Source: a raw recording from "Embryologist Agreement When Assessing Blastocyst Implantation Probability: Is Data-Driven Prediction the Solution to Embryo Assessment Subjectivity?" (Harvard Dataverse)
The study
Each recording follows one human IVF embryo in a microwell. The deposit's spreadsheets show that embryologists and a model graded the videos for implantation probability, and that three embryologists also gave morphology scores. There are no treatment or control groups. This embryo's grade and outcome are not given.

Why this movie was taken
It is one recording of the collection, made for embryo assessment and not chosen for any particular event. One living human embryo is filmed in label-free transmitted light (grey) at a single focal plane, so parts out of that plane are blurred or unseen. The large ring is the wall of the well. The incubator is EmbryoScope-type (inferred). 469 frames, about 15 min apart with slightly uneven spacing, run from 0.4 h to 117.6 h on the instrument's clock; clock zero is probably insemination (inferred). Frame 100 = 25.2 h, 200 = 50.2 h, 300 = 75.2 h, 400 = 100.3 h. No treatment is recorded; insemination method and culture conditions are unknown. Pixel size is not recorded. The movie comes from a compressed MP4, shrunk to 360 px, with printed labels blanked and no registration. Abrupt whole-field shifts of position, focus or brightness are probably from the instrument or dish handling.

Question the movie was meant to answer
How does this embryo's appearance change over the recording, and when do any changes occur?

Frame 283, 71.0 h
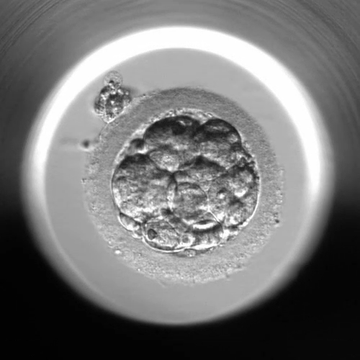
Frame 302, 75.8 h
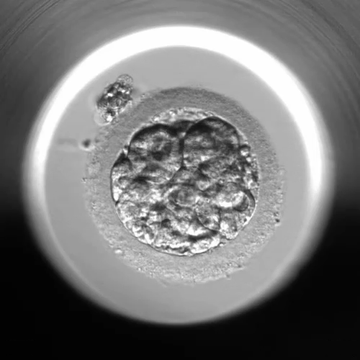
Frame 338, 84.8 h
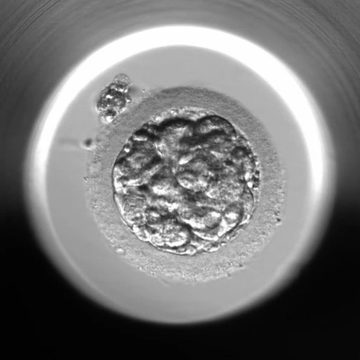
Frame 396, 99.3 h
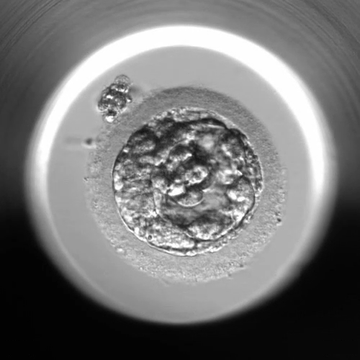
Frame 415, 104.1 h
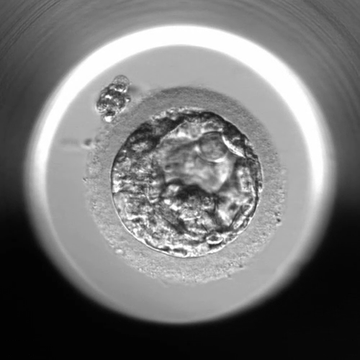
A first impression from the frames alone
The last large blastomere to divide occupied the sector that was later left out of compaction. Seen: one lateral blastomere stays large and smooth from about 66.8 to 71.8 h while the rest of the embryo subdivides, and breaks into small profiles only at 72.5-73.5 h. From about 89.6 to 96.8 h the cells outside the smooth compacted mass lie on this side and below it. Known: in other human embryos, cells excluded at compaction often carry chromosome losses. Inference: a slow lineage, perhaps delayed by DNA damage or missegregation after the uneven first cleavage, may have supplied the excluded cells. Only position links the two, and cells move between 74 and 89 h.

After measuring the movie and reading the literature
Outside cells may trace to one side cell
In one human embryo, a large side cell that split at about 73 hours may have supplied some of the cells later left outside the compacted ball, but it was not the last large cell to divide, was not shown to be slow, and was not the only source of outside cells.

The strongest part of the claim fails. Of three large cells compared, two at the top divide after the side cell, at about 76.5-79 h. The side cell has the size of an 8- to 16-cell blastomere, and a burst of change in its sector at about 60-61.5 h may be its birth, which would give an ordinary cycle of 12-13 h (inference). 'Last', 'third round' and 'slow' are therefore unsupported. The deciding test, following every daughter in all focal planes, cannot be run on this single-plane file.

What is seen: one smooth outline on the left from about 66 to 73 h, partitioned at about 73-74.5 h, when a notch appears on the rim. The change is local to that sector, so it is not a stage jump or focus change. Later a smooth mass lies right of centre with about four groups of cells outside it. Two of the four flank the notch.

The reader worried that cells move between 74 and 89 h. The notch can be followed from frame 293 to 392 with weak spots, and in frames 312-392 none of 80 intervals shows an abrupt change at 130-210 degrees, against 9-25% on the opposite side. Against this, small drift is common to all sectors, the top is quiet too, matching across frames 298-312 is weak (0.13-0.37), and long-lag matching beats chance at only two of four positions. I put 0.55 on at least one rim daughter being left out.

The single plane could have produced part of this: a daughter moving in depth would vanish, another could take its place, and a division along the optical axis would go unseen. Image compression and shrinking lower texture matching, but would not make the notch.

The other two outside groups are not explained; the bottom-left one lies where a different cell with a dark inclusion sat. Of three other movies, one has a similar case, later taken in, one is mixed and one unreadable.

The record does not discuss this and the source paper was not available. Exclusion is common and tied to abnormal early cleavage; excluded cells can carry related chromosome losses. The nearest paper shows that late division in the 8-16 cell round lowers entry to the inner cell mass. Chromosome damage is untested here. What remains new is one tentative trace in one embryo.

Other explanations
1. Positional coincidence, cells having changed places between about 74 and 78 h (frames 298-312). For: weakest matching there (0.13-0.37), weak notch at frames 302-305, single plane. Against: step-by-step patch tracking is unbroken. About 0.35.
2. Exclusion follows poor contact or fragments, not lineage. For: 2 of about 4 outside groups (upper left, bottom left) are not explained by the side cell; the bottom-left one lies where a separate cell with a dark inclusion sat at frames 282-291. Compatible with the best explanation; about 0.6 for those cells.
3. Slow lineage with missegregation or damage. For: no visible division in the sector over frames 312-392; excluded cells elsewhere often show chromosome loss. Against: 2 of 3 large cells divide later; possible cycle is ordinary; the top is quiet too. About 0.1.
4. Focus or instrument artefact for the partition at 73 h. Against: clump drift is about 1-2 px and the correlation drop is local. Below 0.05.

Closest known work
NEAREST: PMC7571684 (opened): 201 refractile bodies traced in 143 human embryos; blastomeres cleaving fifth to eighth in the 8-16 cell round rarely reached the ICM (0-5%) against 27-35% for the first four. Same: human time-lapse, division order linked to allocation. Differs: ICM versus TE, not exclusion from compaction.
PMC9883889 (passages): exclusion alone in 83 of 281 embryos (29.5%); partial compaction goes with whole-embryo delay. Passages read give no tracing to one cell.
PMC10772106 (passages): all embryos with abnormal early cleavage gave partially compacted morulae; proposes self-correction. Embryo-level, not lineage-level.
PMC13124717 (passages): repeats that link in 3,103 transfers.
PMC5575028 (passages): excluded cells with related sub-diploid profiles after abnormal mitosis. Genetic, not tied to late division of an identified cell.
PMC11151110 (opened): larger 2-cell blastomere tends to divide first. Different stage and fate.
LEFT AS NEW: only a tentative label-free trace of one blastomere to some excluded cells, in one embryo.

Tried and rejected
First polar kymograph used a wrong centre and was discarded; refitted in a check. Long-lag patch matching as proof of identity: only 2 of 4 left centres exceed the null, so not used as support. Low drift as specific evidence: rejected, other sectors drift as little. Quiet as proof of arrest: rejected, the top is quiet too. Inner daughters: lost after about frame 300. Direct cleavage into three or more at frame 292: not resolvable. Not run: multi-plane tracing (data absent), blinded scoring across the 143 recordings (only 3 others could be opened), cell sequencing. Searches in checks gave no lineage-level report of late division and exclusion.

